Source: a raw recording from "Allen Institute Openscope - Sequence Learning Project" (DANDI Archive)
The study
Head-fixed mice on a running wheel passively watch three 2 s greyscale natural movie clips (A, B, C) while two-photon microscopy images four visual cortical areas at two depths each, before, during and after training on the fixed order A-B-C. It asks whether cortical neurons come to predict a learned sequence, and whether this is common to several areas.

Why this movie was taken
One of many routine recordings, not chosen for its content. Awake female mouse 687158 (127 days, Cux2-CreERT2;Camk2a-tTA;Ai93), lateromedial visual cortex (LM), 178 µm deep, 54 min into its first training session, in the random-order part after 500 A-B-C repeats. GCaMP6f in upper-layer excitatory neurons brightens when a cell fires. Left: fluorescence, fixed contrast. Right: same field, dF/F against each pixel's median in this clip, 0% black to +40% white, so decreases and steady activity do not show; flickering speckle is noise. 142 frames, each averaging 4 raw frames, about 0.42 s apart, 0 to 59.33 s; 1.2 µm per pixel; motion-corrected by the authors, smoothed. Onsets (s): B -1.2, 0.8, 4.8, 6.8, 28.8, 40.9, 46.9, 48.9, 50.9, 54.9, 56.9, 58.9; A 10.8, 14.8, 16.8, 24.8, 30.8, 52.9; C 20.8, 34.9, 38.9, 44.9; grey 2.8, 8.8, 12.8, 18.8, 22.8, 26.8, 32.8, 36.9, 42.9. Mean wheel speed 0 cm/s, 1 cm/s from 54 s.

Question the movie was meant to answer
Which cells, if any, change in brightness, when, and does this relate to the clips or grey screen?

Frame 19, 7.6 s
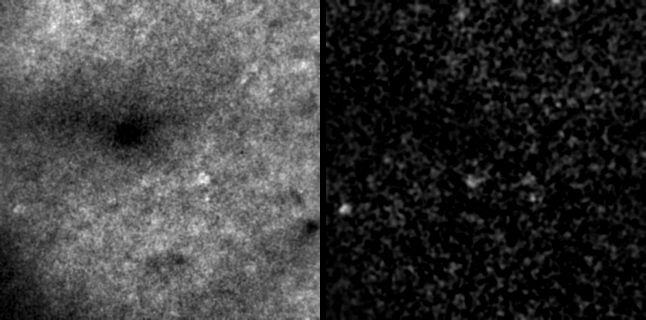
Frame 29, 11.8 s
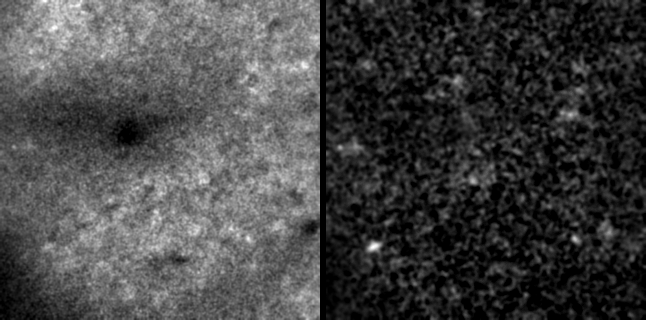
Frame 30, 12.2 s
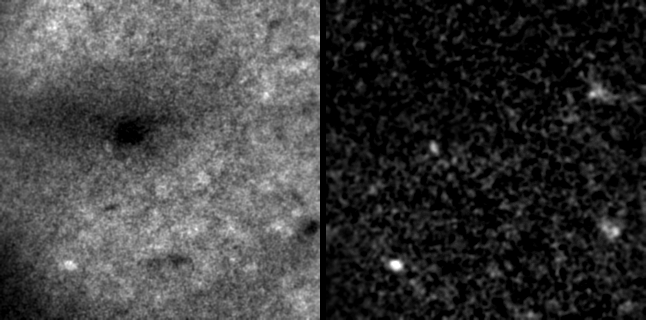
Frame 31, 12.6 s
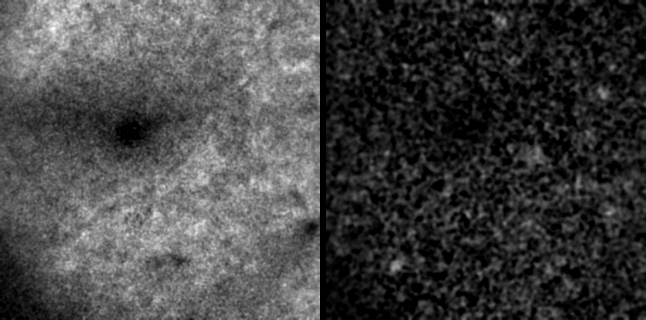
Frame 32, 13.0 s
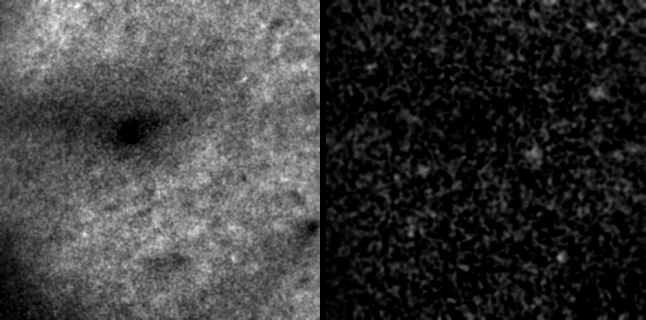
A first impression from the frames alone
One LM layer 2/3 neuron marks the last 0.4 s of clip B, just before the trained B-to-C switch. Seen: it rises or saturates as B ends in ten of eleven B clips (about 0.8, 2.5-2.9, 6.7, 8.8, 30.7, 48.8, 50.5, 52.6, 56.8 and 58.5-58.9 s), whether B, grey or A follows, and at no comparable phase of A, C or grey. The rise often precedes the switch, so surprise at what follows cannot start it. Inference: a late B image could drive it, or a learned timing signal for C could. In this clip both predict the same response. The phase matters because 500 A-B-C repeats had made this the moment just before C.

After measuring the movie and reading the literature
Cells firing at one movie moment, nearly every time
In one mouse, a visual-cortex neuron fired near the end of one film clip in 10 of 11 showings, whatever came next, and did so again four days later in 10 of 10; something in the picture at that moment is the simplest explanation, but neither that cause nor any effect of training could be tested here.

The tests that would decide the learning claim could not be run: these cells before training, and B truncated, reversed or shown as single late images. What follows is a timing observation with an inferred cause.

One layer 2/3 soma in LM brightens near the end of clip B in 10 of 11 showings and at none of the A, C or grey ends. Chance is below the permutation floor, 0.0002, or 0.005 corrected for 20 ROIs. Drift is at most 0.1 px and no frames repeat; display saturation caps amplitude only. Averaging matters for one part: with 0.42 s frames and an unstated label convention, only 1 to 3 of 9 first rises lie wholly before the switch. A fit that allows for averaging puts onset at 1.80 or 1.60 s, before it under either convention. That, and the same response before B, grey and A, makes surprise unlikely and an offset response less likely.

It is not one neuron: 4 of 20 ROIs prefer late B, three of them less reliably. The same field reappears four days later in fixed order (registration 0.83). There n1 fires at 10 of 10 B ends, n3 at 0.90 and n2 at 0.70, while the fourth cell repeats poorly. One AM cell of 27 ROIs in another trained mouse also does so, 10 of 10; three other movies have none.

I favour image content at 80%. Two cells in this field mark the middle of A in both sessions, where nothing switches, and the untrained recording also contains cells locked to moments of a clip. Several measurements go the other way. B-locked cells here are all late, 4 of 20 and then 5 of 30, with none early or middle. The untrained recording has 0 of 28 late-locked cells. The trained AM mouse also has a late-A cell at 6 of 6. A strong image at the end of B would produce the first of these; the untrained control differs in mouse, area, depth and running; and single hits are near chance for so many tests. I therefore leave learned anticipation at 10%. A few off-B events fall at clip ends and others mid-clip.

Nothing here extends beyond four cells in one LM field and one AM cell. The record reports no responses, and no paper on the dataset was found. The nearest paper opened, PMC8397750, already shows sparse, shared movie episodes in V1 with stable timing and unstable gain. In PMC10849505, ramping before a sequence existed at baseline, which warns against reading anticipation from timing. What is left as new is an LM example with shuffled short clips.

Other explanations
1) Learned anticipation of C: about 10%. For: the late-B excess, the trained late-A cell, no late cells of 28 without training. Against: middle-of-A cells are as stable, clip-locked cells exist without training, no late-A cell in 20 ROIs of the main field. The untrained control differs in mouse, area, depth and running. 2) Surprise at what follows: about 2%. Response is the same before B, grey and A, and C next session; fitted onsets precede the switch. 3) B-offset response: about 4%. For: many first rises lie in frames that may straddle the switch. Against: fitted onsets for n1-n3 in both movies and the AM cell are 1.60-1.96 s under either timing convention, the 1.96 s (n3, fixed order, start label) being marginal; cortical latency of about 0.09 s (AM-PM, PMC10619982) would place an offset response after 2.0 s. 4) Generic clip-end signal or eye movement: about 3%. For: n1 at C 1.8 s and A 1.9 s, n2 twice at A 1.8 s, n4 at C 1.7 s. Against: other off-B events are mid-clip (n2 B 0.5 s; n4 B 0.6, A 0.7 s), and n1 has 0 non-B ends in the main movie. Pupil data not available. 5) Running: not the cause; 8 of 10 hits come before 54 s at wheel speed 0, though it may raise gain later. 6) Artefact: under 1%.

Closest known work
Nearest: PMC8397750 (passages opened). Mouse V1 excitatory cells answer a repeated natural movie with sparse episodes (median 0.66 s), stable in timing and unstable in gain over weeks, several cells sharing an episode. Same: brief, time-locked, shared, stable over days with variable gain. Differs: V1, one longer movie, no shuffled clips or sequence training. Left as new: only an LM example with 2 s clips in shuffled order. PMC10619982 (passages opened): movie-fields in 97% of LGN, V1 and AM-PM neurons, median 157 ms in V1; selectivity survives scrambling in visual areas. Differs: electrophysiology, LM not in the passages read. PMC10849505 (passages opened): L2/3 V1 before and after multi-day grating-sequence training; activity at omitted elements, a shift to stimulus-locked responses, and ramping before the next sequence already present at baseline. Same: passive sequence training. Differs: V1, gratings, has the baseline missing here. PMC12696618 (search opening only): sequence plasticity in mouse ACC.

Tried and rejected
A check: ROI-by-phase permutation gave n1 p=0.054 and missed a plainly visible case, because it split the response at the clip boundary, kept slow decay and took a maximum over 20 bins; its nulls were discarded. A check: rise finder missed stepped rises and crashed; redone in 26 and 30. A check's narrow window scored n1 at only 8/11 with 1 event elsewhere (the tenth clip and a boundary frame fell outside it). My first report said no reliable late-A cell was apparent; a check showed this wrong (AM cell 6/6) and it is withdrawn. The fourth cell does not repeat well: z above 3.5 at 4 of 10 B ends four days later, with three off-target events; n2 is above it at 8 of 10, with several bursts early in B. In a check each movie had 9 tests on 18-44 ROIs, so about 2-4 hits per movie at p<0.01 are possible by chance; permutation p is not strict in the fixed-order movie, where labels cycle. The detection measure also dips strongly negative after big transients (up to 10 times), so it can hide small events then. Change in size or onset with training: not tested, since display scaling, saturation and stimulus order differ.

